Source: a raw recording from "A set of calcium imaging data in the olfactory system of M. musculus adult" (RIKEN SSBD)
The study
The authors use in vivo two-photon GCaMP imaging at several stages of the adult mouse olfactory system, comparing activity during nasal airflow and during odors at several dilutions.

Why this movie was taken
It is one trial of a concentration series with amyl acetate, ethyl hexanoate and blank trials. The mouse is living and tracheotomized, with artificial sniffing (one cycle per 0.6 s, inferred). Odor and dilution (amyl acetate 1:8100) are inferred from the file label. GCaMP3 (brighter when calcium rises) reports mitral/tufted cells, inferred to be dendrites in glomeruli. Both panels show the same 509 x 24 µm strip, 0.66 µm per pixel. Top (gray): lightly smoothed fluorescence. Bottom: dF/F against the mean of 48-53 s, 4 µm blur: black no change, red +30%, yellow +80%, white +150% or more, blue -25%, cyan -50%. Detector offset was not subtracted. 207 frames, 0.106 s apart, each the mean of 3 scans, cover 48.0-69.8 s of a 73 s recording. Stimulus times are not recorded; onset near 55 s is inferred from sampled trials of the series; offset is not given. There is no sniff trace and no motion or bleaching correction.

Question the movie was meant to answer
Does fluorescence along the strip change around the inferred odor time or with the sniff cycle, and if so where, when and in which direction?

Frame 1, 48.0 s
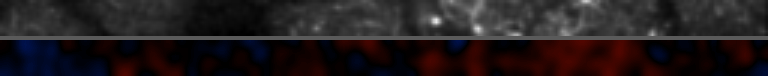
The strip crosses several patches of the olfactory bulb's input layer, where mitral and tufted cells probably spread their apical dendritic tufts inside glomeruli. Each glomerulus is known to gather axons from sensory neurons sharing one odorant receptor. Those axons release glutamate onto the tufts, while periglomerular and short-axon cells restrain both the axon terminals and the tufts. Calcium enters the tufts through glutamate receptors and voltage-gated channels, so GCaMP3 reports excitation directly and inhibition only as a loss of ongoing calcium. Airflow alone can drive the system, because many sensory neurons also respond to the pressure of a sniff. The trial asks whether dilute amyl acetate adds to, or suppresses, that airflow-driven activity, and in which glomeruli.

For now the tufts are in their pre-odor state, about 7 s before the inferred onset. Fine bright processes and a few compact spots fill the best-labelled patches, separated by dim gaps that are probably tissue between glomeruli or blood vessels. Calcium sits slightly above the baseline mean across the brightest patches and slightly below it in a patch at one end. These differences are small and could be sniff-driven or spontaneous activity, noise, or slight motion; one frame cannot separate them.

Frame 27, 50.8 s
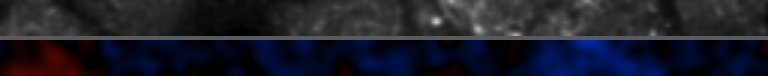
Before any odor is expected, tuft calcium already rises and falls about once every 0.6 s, the inferred sniff cycle, but not in step across glomeruli. The rhythm is clearest in the well-labelled patch next to the one with the brightest processes, which swings between about 9% above and 10% below baseline. The outermost patch at the dim end runs opposite: its largest pulse climbs from about 7% below baseline to 12% above between 48.6 and 49.0 s, while the brighter patches fall, and its later pulses are weaker.

Receptor axons probably release glutamate with each airflow cycle. The blank trial carries the same rhythm in the same patches, so it needs no odor. Mitral and tufted cells are known to lock to different sniff phases without odor (PMC7378796), so a different cell mix or input timing could explain the opposition. Sideways movement in step with the cycle is below about 0.1 µm, so it explains little; a focus rhythm is harder to exclude. The troughs cannot be read as inhibition, since they may simply lie between excitatory inputs.

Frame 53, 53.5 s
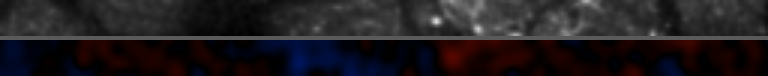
The tufts keep pulsing with the airflow around a slowly wandering pre-odor level, about 1.5 s before the inferred onset, with no lasting rise. In the patch beside the brightest one, calcium peaks at 51.0, 51.6, 52.2, 52.8 and 53.4 s and falls between, so input arrives on essentially every 0.6 s cycle. Its deepest trough, about 15% below baseline at 52.6 s, falls at the usual point of the cycle and rides on a level that has sunk by several percent. The brightest patch follows with smaller swings and sinks to about 6-8% below baseline at 51.9 and 52.6 s.

The outermost dim patch still runs opposite, with small pulses near 51.4, 51.9, 52.6 and 53.1 s, so it has not dropped out; its pulses are only weaker and start from a lower level. Slow wandering of this size also occurs in the blank trial, and may be changing tonic drive or slight focus drift. Any odor effect must exceed both the sniff swings and this drift.

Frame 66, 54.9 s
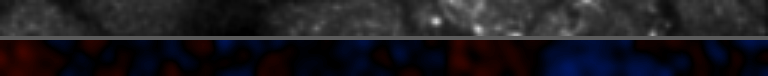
The tufts reach the edge of the inferred odor time still following the airflow, with no sustained response. In the patch with the brightest processes, calcium is modestly above baseline at 53.5, 54.1 and 54.7 s, one peak per 0.6 s cycle. The patch beside it pulses nearly in step around a level a few percent lower, dipping at 53.7, 54.3 and 54.9 s, while the outermost dim patch rises at those same dips. The two neighbors therefore differ in tonic level rather than in timing.

The dips are spaced like sniff troughs and also occur in the blank trial, so they are probably pauses between airflow-driven glutamate bursts. They develop within about 0.2 s, which is quick for GCaMP3, so small focus changes could sharpen them, though the opposite sign in the outermost patch argues against a shared dimming. The dip at 54.9 s is another of these troughs, and cannot be called inhibition.

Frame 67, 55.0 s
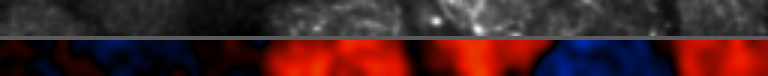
At the inferred odor onset, the tufts of three separate glomeruli are excited together, within a single 0.1 s step. Calcium jumps to about 20-25% above baseline, averaged over the patch with the brightest processes, a large patch across the dark gap from it, and the end patch on its other side, and to about 37% along the brightest forked process. Probably the first odor-laden sniff has made sensory axons with suitable receptors release glutamate onto these tufts in near synchrony. The rises stop sharply at patch borders and the processes brighten in place, so a focus shift is unlikely.

The patch between the brightest one and the end patch sits roughly 9% below baseline, and the dim patches at the far end barely change, which fits receptor-specific input. The low patch is only in its usual sniff trough, as deep as those at 53.7 and 54.3 s, so no inhibition needs to be invoked. The end patch had kept within about 5% of its baseline before this, so its jump is new. Whether the joint rise outlasts this sniff will test the odor reading.

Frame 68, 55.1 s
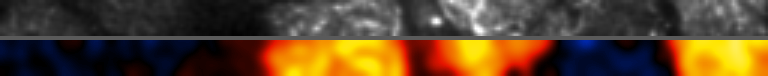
The same three glomeruli are still being driven harder: calcium in their tufts grows two- to threefold within 0.1 s, to about 50-75% above baseline on average, highest in the end patch. This exceeds every pre-odor swing, and the blank trial shows no such rise, which strengthens the odor reading. Glutamate from receptor axons probably keeps depolarizing the tufts, opening voltage-gated calcium channels, and dendritic glutamate release within each glomerulus is known to amplify such input. GCaMP3 also lags calcium, so part of this climb may report entry that has already happened.

The patch between the brightest one and the end patch stays slightly below baseline, as is usual at this point of its sniff cycle, and does not sink as its neighbors' excitation grows. Strong lateral inhibition is therefore not visible there, although stray light from the neighbors could hide a small decrease. The far dim patches also stay near baseline. The slight rise in the dark gap is probably out-of-focus light from the active tufts on either side.

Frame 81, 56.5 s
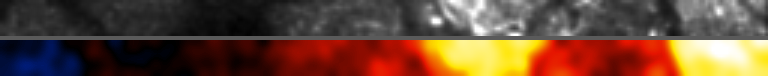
The glomeruli excited together at onset now part ways, so the odor response outlasts the first sniff in some but not others. Tufts in the brightest patch climb to about double their baseline, and the end patch reaches about 140-150% above baseline at 55.7 s and is already slightly lower by 56.5 s. Both pulse from the start, with highs near 55.3, 55.7-55.8 and 56.3 s, so their receptor axons probably release glutamate on each airflow cycle. In the large patch across the dark gap, calcium peaks near double its baseline at 55.4 s, then falls to under 20% above baseline by 56.5 s. Its processes dim in place while neighbors stay bright, so focus loss or odor offset is unlikely. The fall is slow enough to be mostly GCaMP3 decay after a brief burst, ended perhaps by receptor adaptation, by periglomerular inhibition, or by depolarization that blocks firing.

The previously low patch is now weakly excited, with sniff-spaced highs of about 14, 26 and 21% at 55.3, 55.8 and 56.5 s. Stray light alone fits poorly, because it was below baseline at 55.1 s beside already bright neighbors. The blank trial shows a smaller rise there from about 56 s, so part of it may not be odor-driven.

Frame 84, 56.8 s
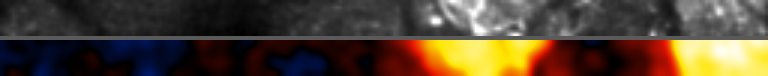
The odor drive is now concentrated in two glomeruli, and both pass through a sniff trough. In the brightest patch calcium drops from about 90% to 72% above baseline and recovers to 82% by 56.8 s; in the end patch it drops from about 120% to 98% and returns to 117%. The dip comes about 0.6 s after the last, so each airflow cycle probably brings a new burst of receptor glutamate, with GCaMP3's slow decay bridging the gaps.

The patch between them falls from about 20% above baseline to 6% within 0.3 s, half a cycle, and is still low at 56.8 s when its neighbors are already rising. Its earlier rise was therefore not mainly their stray light, and its bursts come later in the cycle. Each sniff probably brings it only a brief, weak input, perhaps cut short by periglomerular inhibition.

The large patch across the dark gap reaches baseline, which supports a transient burst there. The far dim patches stay within a few percent of their pre-odor range, so inhibition is not shown.

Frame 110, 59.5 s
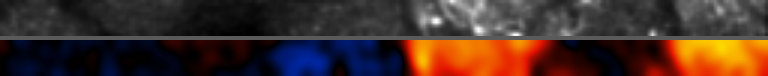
The two strongly driven glomeruli lose excitation gradually while pulsing with every sniff. From 56.9 to 59.3 s the end-patch peaks fall from about 126% to 78% above baseline and the brightest-patch peaks from about 88% to 59%, with troughs 0.6 s apart sinking alongside; 59.5 s is itself a trough. Each sniff probably still brings input, weakened by receptor adaptation, inhibition of axon terminals or fading odor.

One element does the opposite. Beside the dark gap, a compact structure about 8 µm across with a tapering process, probably a tufted or other juxtaglomerular cell body or a thick dendrite, climbs from about 26% to 60-65% with little pulsing. Its neighboring bright spot does not move or brighten, so a tissue shift does not explain it; slowly accumulating calcium does.

The large patch across the gap settles about 10% below baseline from 57.4 s. This outlasts several sniffs, and the blank trial shows no such fall, so inhibition, blocked firing or adapted axons are probably removing its ongoing drive. The patch between the strong responders pulses about 0.1 s behind them around a falling mean; its dips are sniff troughs.

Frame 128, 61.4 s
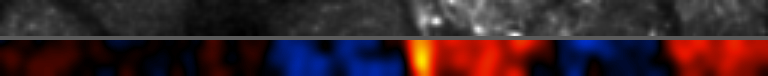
The two strongly driven glomeruli keep pulsing together while their excitation wanes. Calcium in their tufts is high at 59.9, 60.5 and 61.0 s and low at 60.2, 60.8 and 61.4 s, matching the inferred 0.6 s sniff cycle. Each sniff probably still brings a burst of receptor glutamate, but peaks and troughs both sink: in the end patch peaks go from about 69% to 54% above baseline and troughs from 44% to 20%, in the brightest patch from about 55% to 44% and from 35% to 20%. Adaptation, presynaptic inhibition or odor clearance could weaken the bursts.

The compact structure beside the dark gap keeps gaining calcium, from about 62% to 66-75%, with only slight sniff ripple. It behaves as a slow integrator, or receives a sustained input its bright neighbor lacks.

The large patch across the gap stays about 10-12% below baseline without clear pulsing. This fits lasting suppression of its airflow drive and argues against whole-field motion causing the pulses. The patch between the strong responders still pulses slightly late, around a level just below baseline.

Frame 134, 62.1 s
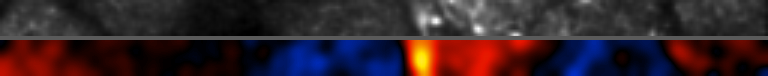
The two glomeruli that pulsed together now separate: one still answers the sniff while the other goes silent. In the brightest patch, tuft calcium rises from about 20% to 45% above baseline at 61.7 s, 60% along its forked process, then falls back by 62.0 s. That peak comes 0.6 s after the last, so airflow probably still brings receptor glutamate. The end patch shows no matching pulse and sinks from about 20% to 5%, a decay GCaMP3 could show once input fails. In other odor trials from this mouse, strongly driven patches also collapse between about 61.0 and 61.6 s, so the odor probably ended near 61 s and the end patch lost its drive first. The brightest patch may have a more sensitive receptor that residual odor still reaches.

The patch between them briefly regains baseline at 61.8-61.9 s, slightly later than the brightest patch. The two dim far patches keep alternating: the inner rises at 61.8 s as the outermost is low, then the outermost reaches about 14% at 62.1 s. The suppressed large patch remains about 12% low, and the gap-edge structure holds near 75%.

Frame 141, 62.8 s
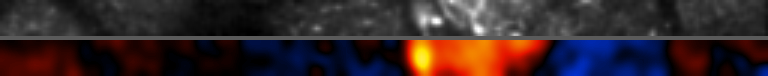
The brightest patch keeps answering each sniff, and its decline has stalled. Calcium along its forked process climbs from about 30% to 60% above baseline at 62.3 s, drops back by 62.6-62.7 s, and is rising again at 62.8 s. The peak again comes 0.6 s after the last and is no smaller, so its axons probably still release glutamate with each airflow cycle, whether or not odor remains. The end patch is now within a few percent of baseline, without a clear pulse.

The patch between them again comes closest to baseline about 0.1 s after its neighbor's peak, then sinks to about 13% below at 62.7 s; brief, late input followed by decay or inhibition could explain this. The two far patches repeat their alternation, the inner high at 62.3-62.4 s and the outermost at 62.7 s, as they did before odor and in the blank trial, so their sniff phases probably differ.

The gap-edge structure reaches its highest calcium, near 75-80%. The suppressed large patch moves partway to baseline only at 62.8 s, too briefly to call recovery.

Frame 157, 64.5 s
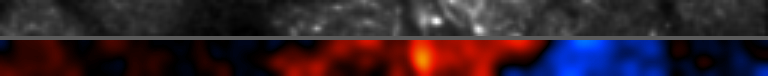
The large patch across the dark gap now comes out of its long suppression. Averaged over the patch, calcium in its tufts is about 7% below baseline at 63.1 s, at baseline by 63.7 s, and about 10% above by 64.2 s, nearer 20% on its brightest processes. It holds there at 64.5 s while the brightest patch falls, which argues against shared motion. Inhibition may have lifted, blocked firing may have recovered, or receptor axons may be responding again as odor thins; the delay after its probable end near 61 s would suit slow clearance or rebound.

Over the same two seconds the compact gap-edge structure loses calcium, from about 79% to 47%. The two may belong to one circuit, or both may follow the same fading odor.

The patch between the brightest and end patches sinks from about 9% to 22% below baseline, further than the roughly 5% sag in the blank trial, so suppression or lost drive is likely. Its small pulses persist, shallowest at 63.7 and 64.2 s near the brightest patch's peaks. The end patch stays near baseline. The far patches still alternate.

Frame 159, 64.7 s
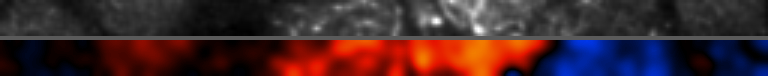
A new sniff cycle is probably exciting the tufts, and the large patch across the dark gap, recently released from suppression, now takes part. In the brightest patch, calcium along the forked process climbs from about 21% to 49% above baseline over two 0.1 s steps. This comes about 0.5-0.6 s after its 64.2 s peak, as expected if receptor axons release glutamate with each airflow cycle. The large patch rises with it, from about 10% to 21% on average. That strengthens the case that its sensory input is effective again, although one rise cannot show regular sniff locking.

The patch between the brightest and end patches becomes slightly less depressed, from about 22% to 15% below baseline, so any sniff input there remains too weak to overcome inhibition or lost drive. The inner far patch rises as the outermost falls, repeating their alternation. The gap-edge structure ignores the pulse and goes on losing calcium. These opposite changes argue against a shared focus shift.

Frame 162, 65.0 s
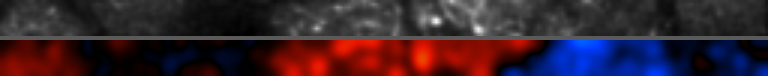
The brightest glomerulus is passing into the trough of its sniff cycle: with the burst of receptor glutamate probably over, calcium along its forked process falls from about 49% to 18% above baseline within 0.3 s, fastest after 64.8 s. Calcium clearance and GCaMP3 unbinding can probably account for much of this half-cycle fall without added inhibition. The large patch across the dark gap slips only from about 21% to 17%, so its recovery persists with weaker sniff modulation. Its input may be more prolonged, or its tufts may fire more tonically.

The outermost far patch runs opposite, staying near baseline until 64.9 s and then rising to about 12% in one step as its inner neighbor sinks to baseline. This late rise, roughly half a cycle after the brightest patch's peak, further supports different sniff phases and fits poorly with a shared dimming.

The patch between the brightest and end patches deepens from about 15% to 20% below baseline, so suppression or lost drive continues there. The gap-edge structure falls further, to about 33%. The end patch remains just below baseline.

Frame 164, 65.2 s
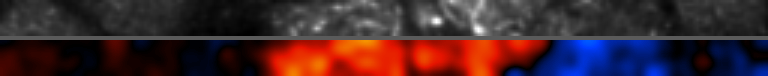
The next sniff is probably exciting the tufts again, and the large patch across the dark gap now leads. Calcium there begins rising at 65.1 s and reaches about 35% above baseline by 65.2 s, its highest since the onset burst. In the brightest patch's forked process it remains near its trough at 65.1 s, then climbs from 20% to 40% in one step. The rise comes about 0.5 s after the last one, which supports sniff locking in both. In the blank trial the large patch's small pulses also run slightly ahead of the brightest patch's, so its receptor axons probably respond earlier in the airflow cycle rather than being newly primed by the odor.

The outermost far patch falls from about 12% to 5% as these rise, keeping its opposite phase. The patch between the brightest and end patches stays about 17-23% low with only a slight upward step, so renewed airflow input still does not overcome its suppression or lost drive. The end patch stays slightly below baseline.

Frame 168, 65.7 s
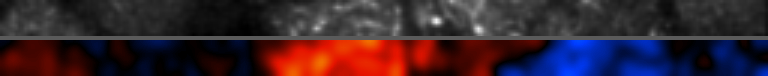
The brightest glomerulus drops into its next sniff trough, while the large patch across the dark gap pulses slightly ahead of it. In the brightest patch's forked process, calcium holds at about 40% above baseline until 65.4 s, then falls to about 11% by 65.7 s, below its 65.0 s trough. The receptor glutamate burst has probably ended, and the lower trough fits fading drive.

The large patch sags from about 35% to 26% at 65.5-65.6 s and is already back near 32% by 65.7 s, while the brightest patch is still falling. Its excitation therefore carries a small, early sniff pulse on a sustained base, more than tonic firing alone. Receptor input that is renewed each cycle, on top of lasting release from inhibition or rebound, could produce this.

The outermost far patch rises from near baseline at 65.4 s to about 9%, roughly 0.6 s after its last rise and again as the brightest patch falls, in line with its opposite sniff phase. The patch between the brightest and end patches stays low, shallowest at about 13% below baseline at 65.5 s and 19% at 65.7 s, so any sniff input remains weak.

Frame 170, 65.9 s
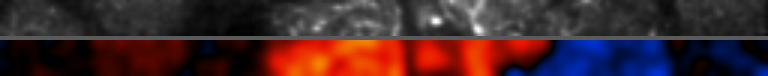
The next sniff is probably re-exciting the brightest glomerulus, so its low at 65.7 s was not a loss of input. Tuft calcium climbs from about 11% to 39% above baseline along its thick forked process within 0.2 s, and less in the surrounding finer tufts. The rise comes about 0.6 s after the one at 65.2 s, as expected if receptor axons release glutamate once per airflow cycle. The uneven gain could mean denser input to that dendrite, or less out-of-focus haze diluting its signal; sideways movement in step with the sniff is below about 0.1 µm, too small to create it.

The large patch across the dark gap gains only a little, from about 32% to 37%, which fits small sniff pulses riding on sustained excitation rather than purely tonic firing.

The inner far patch rises to about 7% as the outermost returns to baseline, again fitting different sniff phases. The patch between the brightest and end patches stays about 15-18% low, so its suppression or lost drive persists.

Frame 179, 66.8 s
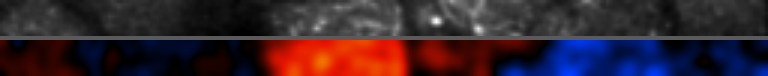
The brightest glomerulus completes two more sniff cycles and loses most of its excitation between bursts. Calcium along its forked process peaks at about 40% above baseline at 66.0 s and 38% at 66.5 s. It falls to about 15% at 66.2-66.3 s and 9% at 66.8 s, troughs roughly 0.6 s apart, so receptor axons probably still release glutamate once per airflow cycle. The falls take about 0.3 s, rather fast for GCaMP3, so small focus changes may sharpen them. Breathing is an unlikely source, since this mouse breathes through the trachea while air is drawn separately through its nose, and sideways movement at the sniff rate is negligible.

The large patch stays at about 35-42%, with small sniff pulses that again crest slightly before the brightest patch's. The outermost far patch rises weakly at 66.3 s and again at 66.8 s, opposite the brightest patch, which favors a different sniff phase over shared dimming. The gap-edge structure has lost most of its calcium and is near 10-15%. The patch between the brightest and end patches stays 11-21% low, shallowest near 66.5 s, so any sniff input remains too weak to offset its suppression or lost drive.

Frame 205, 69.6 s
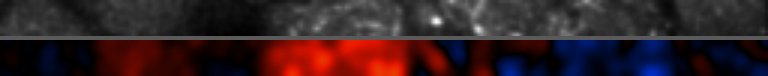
The glomeruli that stayed excited after the odor are now winding down, while airflow still paces the input. Along the brightest patch's forked process, sniff peaks 0.6 s apart fall from about 27% above baseline at 67.2 s through 19% at 68.3 s to 10% at 69.5 s, and troughs reach baseline. Receptor bursts have probably weakened through adaptation, inhibition or odor clearance.

The large patch across the dark gap holds near 40% until 68.2 s, then sinks unevenly to about 25%, so its sustained excitation is fading too. Paired gains and losses on the bright process beside the gap fit a slow sideways tissue drift of roughly 0.3-0.4 µm since the start; it affects thin edges more than whole patches.

The outermost far patch is high near the brightest patch's troughs and its inner neighbor near the peaks, in keeping with their opposite sniff phases. The patch between the brightest and end patches recovers slowly while pulsing: troughs stay about 16-19% low, but its peaks now come within 6-10% of baseline. Some airflow drive is returning, or suppression is easing; full recovery is not seen.

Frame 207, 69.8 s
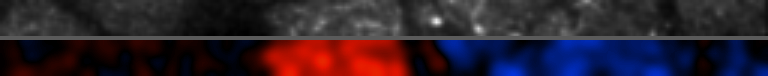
The brightest glomerulus enters another sniff trough, now with little odor-evoked excitation left to hold it up. Calcium along its forked process slips from about 6% above baseline to 6% below within 0.2 s, about 0.6 s after the trough at 69.2-69.3 s. Receptor bursts have probably become too weak to keep calcium raised between sniffs. The patch beside it falls from about 6% to 14% below baseline in the same trough, as it did in step with its neighbor before odor, so new inhibition is not shown. The end patch stays a few percent low.

The large patch across the dark gap is still about 23-25% up, so its late excitation persists through the trough, though weaker than before. The inner far patch falls to near baseline as the outermost rises faintly, keeping their opposite sniff phases.

The recording thus ends with glomeruli in different states: one still moderately excited, one back near baseline but weakly sniff-paced, and one still low between sniffs, through suppression, lost airflow drive or drift.

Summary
Sensory axons sharing a receptor release glutamate onto mitral/tufted dendrites in a glomerulus, while local interneurons restrain both. GCaMP3 reports the resulting calcium in what are probably these dendrites. From 48.0 to 54.9 s the tufts pulsed weakly every 0.6 s, as in the blank trial. At 55.0 s three glomeruli brightened together, reaching about 50-75% above baseline by 55.1 s. They then diverged. The brightest patch doubled its baseline by 55.8 s, then declined with 0.6 s pulses, ending slightly below baseline. The end patch peaked near 140-150% at 55.7 s, pulsed in step, stopped after about 61 s and was near baseline by 62.1 s. The large patch across the dark gap nearly doubled at 55.4 s, sat about 10% low from 57.4 to 62.7 s, then rose again to about 40% by 66-68 s. A compact structure beside that gap did the reverse, rising slowly to nearly 80% at 62-63 s and fading by 67 s. The patch between the brightest and end patches was weakly, briefly excited, then sank to about 20% low near 65 s and partly recovered. Unequal receptor input, adaptation and inhibition probably shaped these courses.

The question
Largely answered. Fluorescence clearly changes at the inferred odor time: at 55.0-55.1 s three glomeruli rise within bounded patches, while the far patches and the in-between patch do not. The blank trial shows no such step, only drifts of about 10%, so odor is the probable cause. Later changes go both ways: at 62.1 s the large patch is low while the brightest is raised, and at 65.2 s both are raised while the in-between patch is low. Pulses near 0.6 s occur throughout, with or without odor, in different phases; odor enlarges them in the responding patches. They match the inferred sniff cycle, but without a sniff trace or stimulus times, locking and exact onset and offset remain inferred; other odor trials suggest offset near 61 s. Sideways drift stays near 0.4 µm or less. The decreases could be inhibition, blocked firing or lost airflow drive, with focus drift possible for the smallest.

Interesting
1. The large patch went from burst to suppression to renewed excitation. With amyl acetate 1:300 and ethyl hexanoate 1:100 it also burst and fell below baseline, but showed no renewed excitation by 69.8 s. The sequence is certain, its cause is not: thinning odor may release a very sensitive receptor channel from block or inhibition, or this is an offset response, as juxtaglomerular cells can show (PMC3578271). Log odor concentration, vary duration, and image receptor axons beside the dendrites.

2. The compact gap-edge structure was high while the large patch was low, and faded as it recovered. In the 1:300 trial it stayed high to the end, as the patch stayed low; it barely rose with ethyl hexanoate 1:8100 beyond its neighbors. Confidence is high for the course, low for identity or any causal link. Image it in depth, identify its cell type, and silence it during odor.

3. The two far patches pulse in nearly opposite sniff phases, before odor and in the blank too. Confidence is high for the opposition, low for its origin; mitral and tufted cells lock to different phases without odor (PMC7378796). Record airflow, change the sniff rate, and compare with axon imaging.

